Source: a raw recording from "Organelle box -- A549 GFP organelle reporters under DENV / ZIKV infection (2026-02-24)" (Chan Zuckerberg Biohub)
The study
Live A549 human lung adenocarcinoma cells, each well carrying one GFP-tagged organelle marker, were imaged in 3D every 6 h on a spinning-disk confocal, in two uninfected replicate wells, a Dengue-infected well and a Zika-infected well per marker.

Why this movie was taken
It is one of nine Dengue fields (well C5) for the RAB11A marker, part of a survey of organelles under infection; it was not chosen for what it shows. Left: GFP-tagged RAB11A, marking recycling endosomes, as a maximum projection that may not span the cells' whole depth, reduced in size, gamma 0.7, fixed contrast; the brightest parts can saturate. Right: label-free phase reconstructed from brightfield, one plane. There are four frames, at 0, 6, 12 and 18 h after the first; filming began a few hours after virus was added, dose not given. 0.352 µm per pixel. No channel reports which cells are infected. Cells can move, divide or detach unseen between frames. Bleaching, drift and focus are uncorrected, and fields of one well may overlap.
Question the movie can help address: do the distribution and brightness of RAB11A, and the cells' shape and number, change over 18 h in the Dengue-exposed well, and does this differ from uninfected and Zika wells?

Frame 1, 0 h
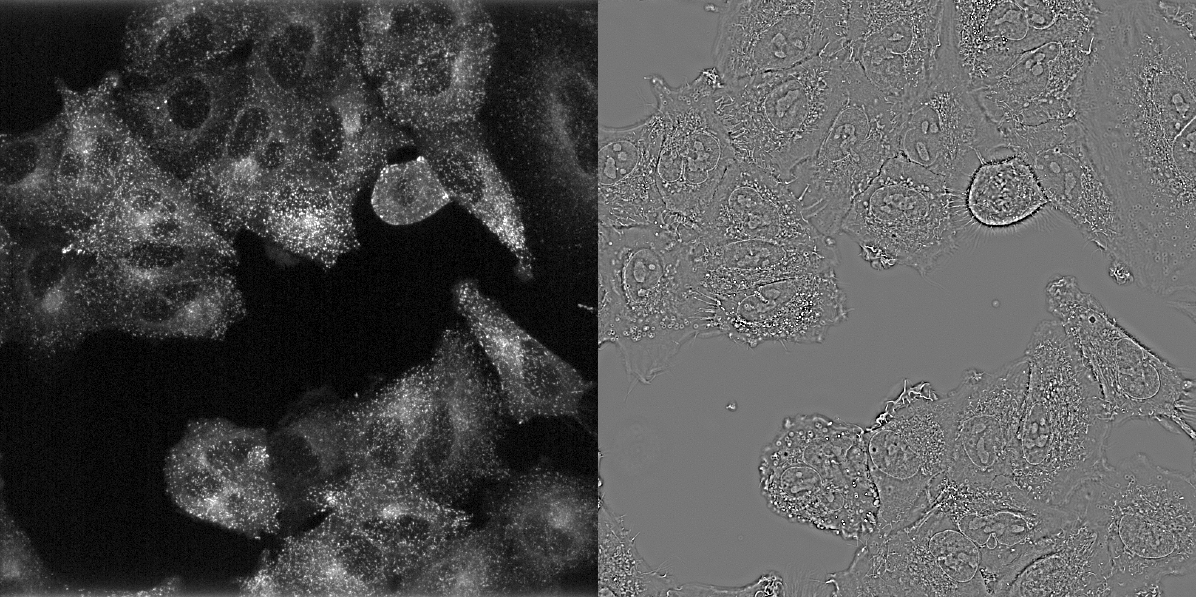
These A549 lung epithelial cells use RAB11A, a small GTPase, to recycle internalised receptors and membrane. In its GTP-bound form it recruits effectors that link vesicles to motors, carrying cargo from a pericentrosomal compartment back to the surface. Dengue virus enters by endocytosis, fuses from acidified endosomes, replicates on ER membranes and leaves through the secretory route, so the experiment asks whether recycling endosomes or the cells themselves change as infection proceeds.

At this first time point most cells look healthy: they lie flat in two islands facing bare substrate, with clear nuclei and nucleoli in phase. RAB11A marks many small, separate endosomes across the cytoplasm, largely sparing the nuclei, and in many cells they crowd beside the nucleus, as expected for a pericentrosomal recycling compartment. Some cells bordering the gap also carry dense endosomes toward their free edge or tapered tip, possibly supplying membrane for protrusion. Marker level varies between neighbours, probably from differences in expression or cell thickness.

One cell has rounded up, held by fine retraction fibres, with more diffuse RAB11A and bright spots at its contact corners. It may be entering mitosis or losing adhesion; a single frame cannot decide. Nothing here identifies infected cells.

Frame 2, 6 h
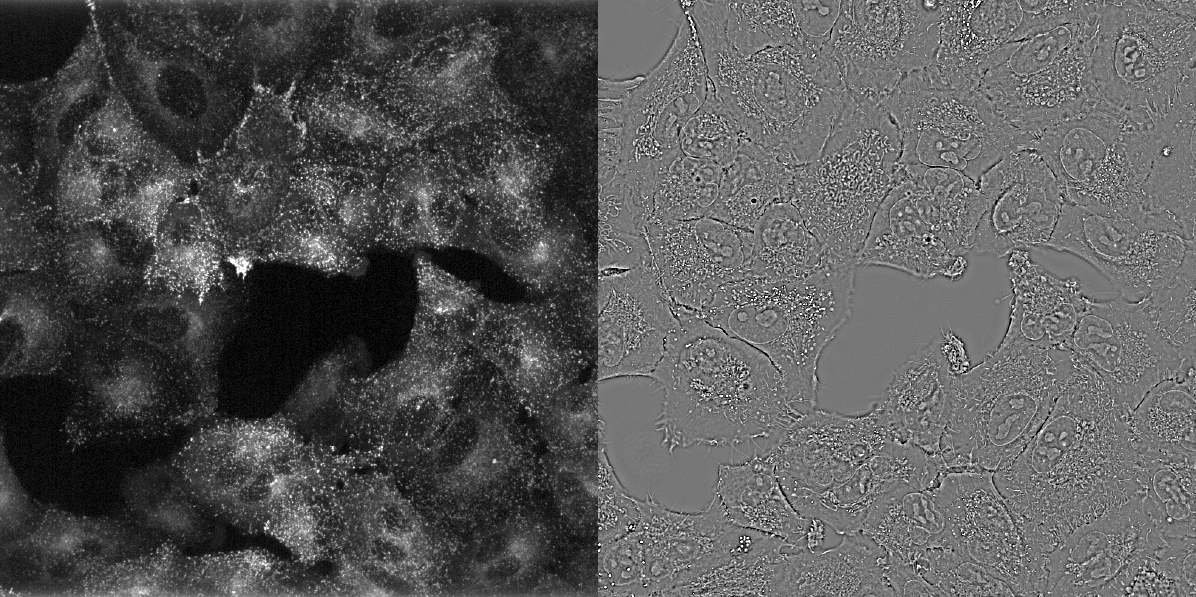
The two A549 islands have spread and crept toward each other, so bare substrate that separated them is now reduced to a few smaller gaps, with the fronts joined on either side of the central one. Cells and thin lamellae occupy the former gap. Migration and spreading probably did most of this; division may have added cells, though stage drift could also change which cells are in view.

RAB11A remains in scattered small endosomes with juxtanuclear clusters, so the recycling compartment shows no obvious collapse or dispersal. Some cells pack endosomes densely at tips and free edges, including one very bright cluster beside the central gap, fitting polarised delivery of membrane and integrins, known from other migrating cells, though cargo is not seen here.

The rounded cell is no longer recognisable. It may have divided and respread, flattened or detached. Nuclei and nucleoli look intact, and no widespread rounding or loss suggests Dengue cytopathic damage, though this does not exclude infection.

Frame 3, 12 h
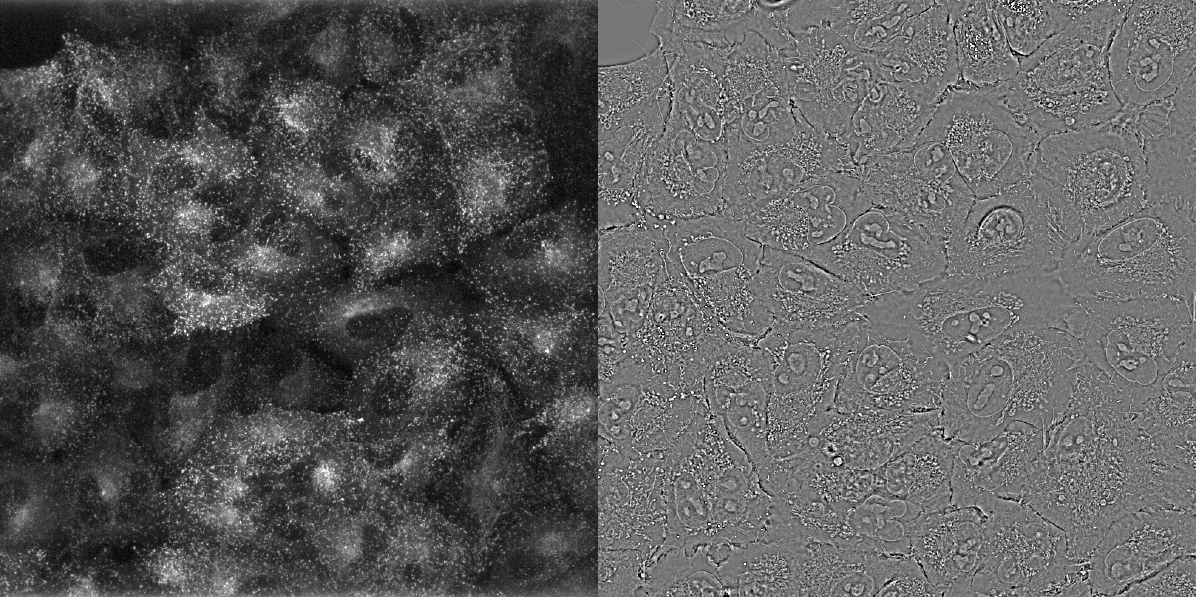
The A549 cells have closed the central gap into a nearly continuous sheet, leaving under 1% of the field bare, at one corner. Phase shows nucleated cells and smooth, organelle-poor lamellae across the former gap, including places where RAB11A is very faint, so low marker there does not mean empty substrate. Migration and spreading probably did most of this, with division possibly adding cells. One uninfected field of this dataset also closes by 12 h, so closure is not a Dengue effect.

The intense RAB11A cluster beside the gap is gone, and many cells now show a distinct juxtanuclear patch among scattered endosomes. With few free edges left, cells may send less recycling membrane to protrusions, but losing retracting tails would remove edge clusters too. One cell still packs endosomes along the border facing dim neighbours, perhaps left over from its leading edge.

In at least five cells, granular organelles have gathered into a compact zone beside the nucleus, which is notched or lobed around it, and the RAB11A patch often lies over the same zone. This could be ordinary clustering at the centrosome, where recycling endosomes collect, or the start of virus-driven membrane reorganisation; uninfected cells sometimes show it too. One cell has a sharply outlined, rounder nucleus, which does not identify infection. The sheet shows no widespread rounding or loss.

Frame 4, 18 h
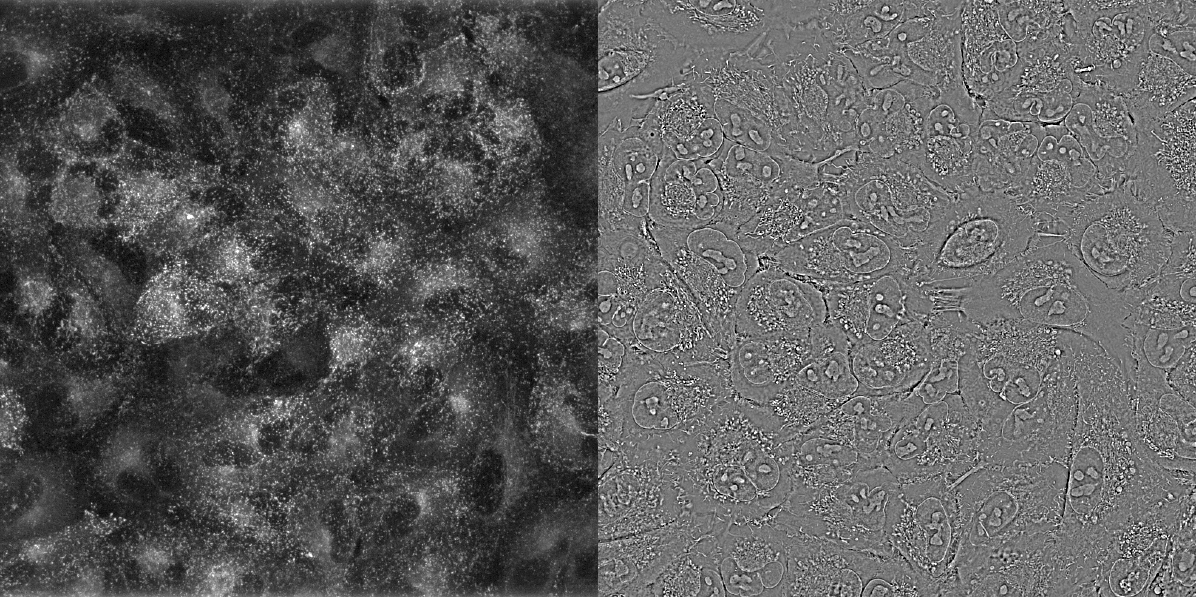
Many A549 cells now have nuclei bent into crescents or lobes around a compact, granular zone of packed organelles. At least ten cells show this clearly, more than at 12 h, and the RAB11A patch commonly lies over the zone, as expected if recycling endosomes and other organelles share the centrosomal region. Dengue and Zika viruses can gather ER into a juxtanuclear replication compartment, and the Zika one makes the nucleus concave (PMC8699624). The look here fits an early stage of that, but in that study mature Dengue compartments appeared only at 48 h. Crowding or ordinary A549 variation could also contribute, and uninfected fields contain a few such cells, though fewer. No virus or ER signal confirms it.

The sheet is now confluent but still rearranging: cells and smooth lamellae cover the last bare corner, and many neighbours have shifted. Parallel, straight fibres between cells near the centre look like retraction fibres, suggesting that cells still pull on the substrate and one another. RAB11A endosomes remain widespread, and the patches look softer. Some puncta appear as short streaks, perhaps tubules, though movement or focus could cause this. The dense band that one cell held against dim neighbours is no longer recognisable there.

The cell with the sharply outlined nucleus probably persists, its nucleus now oval; similar cells occur in uninfected fields, so it is no sign of infection. Closely paired nuclei may reflect division or binucleation. No widespread rounding or loss is visible, so any Dengue effect by 18 h is on internal organisation rather than survival.

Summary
A549 cells use RAB11A to return internalised receptors and membrane to the surface, with vesicles moving between a juxtanuclear compartment and the periphery. At 0 h two islands of flat cells face bare substrate, with scattered RAB11A endosomes that crowd near many nuclei and at some free edges and tips. One cell is rounded and held by retraction fibres. By 6 h the islands have spread and joined on either side of a central gap, where one edge carries an intense RAB11A cluster, and the rounded cell is no longer recognisable. By 12 h the gap has closed, the cluster is gone and many cells show a juxtanuclear patch. Bare substrate falls from about 23% of the field to 7%, under 1% and none. Alongside closure, more cells gather granular organelles into a compact zone beside a notched or lobed nucleus, clearest at 18 h, with the RAB11A patch commonly over it. Migration and spreading probably closed the gaps, with division possibly adding cells. No widespread rounding or loss is seen, so most cells stayed attached, whether or not they were infected.

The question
Closure and the loss of edge clusters need no Dengue: two uninfected fields, a second Dengue field and two Zika fields also fill in, to differing degrees. Scattered RAB11A endosomes and juxtanuclear patches persist in all four frames here and also occur in uninfected cells. Average RAB11A signal over covered area rises about 20% here by 18 h, but only about 5% in the other Dengue field and 2–5% in the uninfected fields, while it falls 6–12% in the Zika fields. The rise is not reproduced within the Dengue well, and crowding and thickness could cause it, so no Dengue effect on RAB11A can be claimed.

Internal cell shape may differ. Judged by eye at 18 h, roughly a quarter of nuclei in sampled parts of two Dengue fields bend around a granular zone, against one or two of about 45 in two uninfected fields. Phase texture over the cells also rises from 0 to 18 h in the Dengue and Zika fields but not in the uninfected ones, though focus and density could affect it. The two Zika fields contain strongly vacuolated or shrunken cells that this Dengue field lacks. One well per virus, few fields and no infection label make these leads, not proof.

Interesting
1. Nuclei bend around a compact granular zone in more cells by 12 and 18 h. Related work shows Zika and Dengue viruses gathering ER beside the nucleus, with the nucleus concave in Zika infection, but mature Dengue compartments only at 48 h (PMC8699624). The shape is clear; its viral cause is moderately plausible, since some uninfected cells show it. ER, centrosome and dsRNA labels in the same cells, scored blind against density-matched uninfected wells, would decide, and would show whether RAB11A is displaced or simply shares the centrosomal region.

2. RAB11A packs into some tapered tips and free edges at 0 and 6 h, and some tips carry compact, ruffled knobs in phase. This could be delivery to protrusions or, equally, membrane collecting in retracting tails. The enrichment is clear; its role is uncertain. Similar tips occur in uninfected fields. Imaging every minute with labelled integrin or transferrin, with RAB11A depletion, would separate these.

3. One cell has a sharply outlined nucleus at 12 h, and probably the same cell has an oval one at 18 h. Similar cells in uninfected fields make infection an unnecessary explanation; local thickness, stress or division remain possible. Phase z-stacks, a DNA label and frequent imaging would test this.

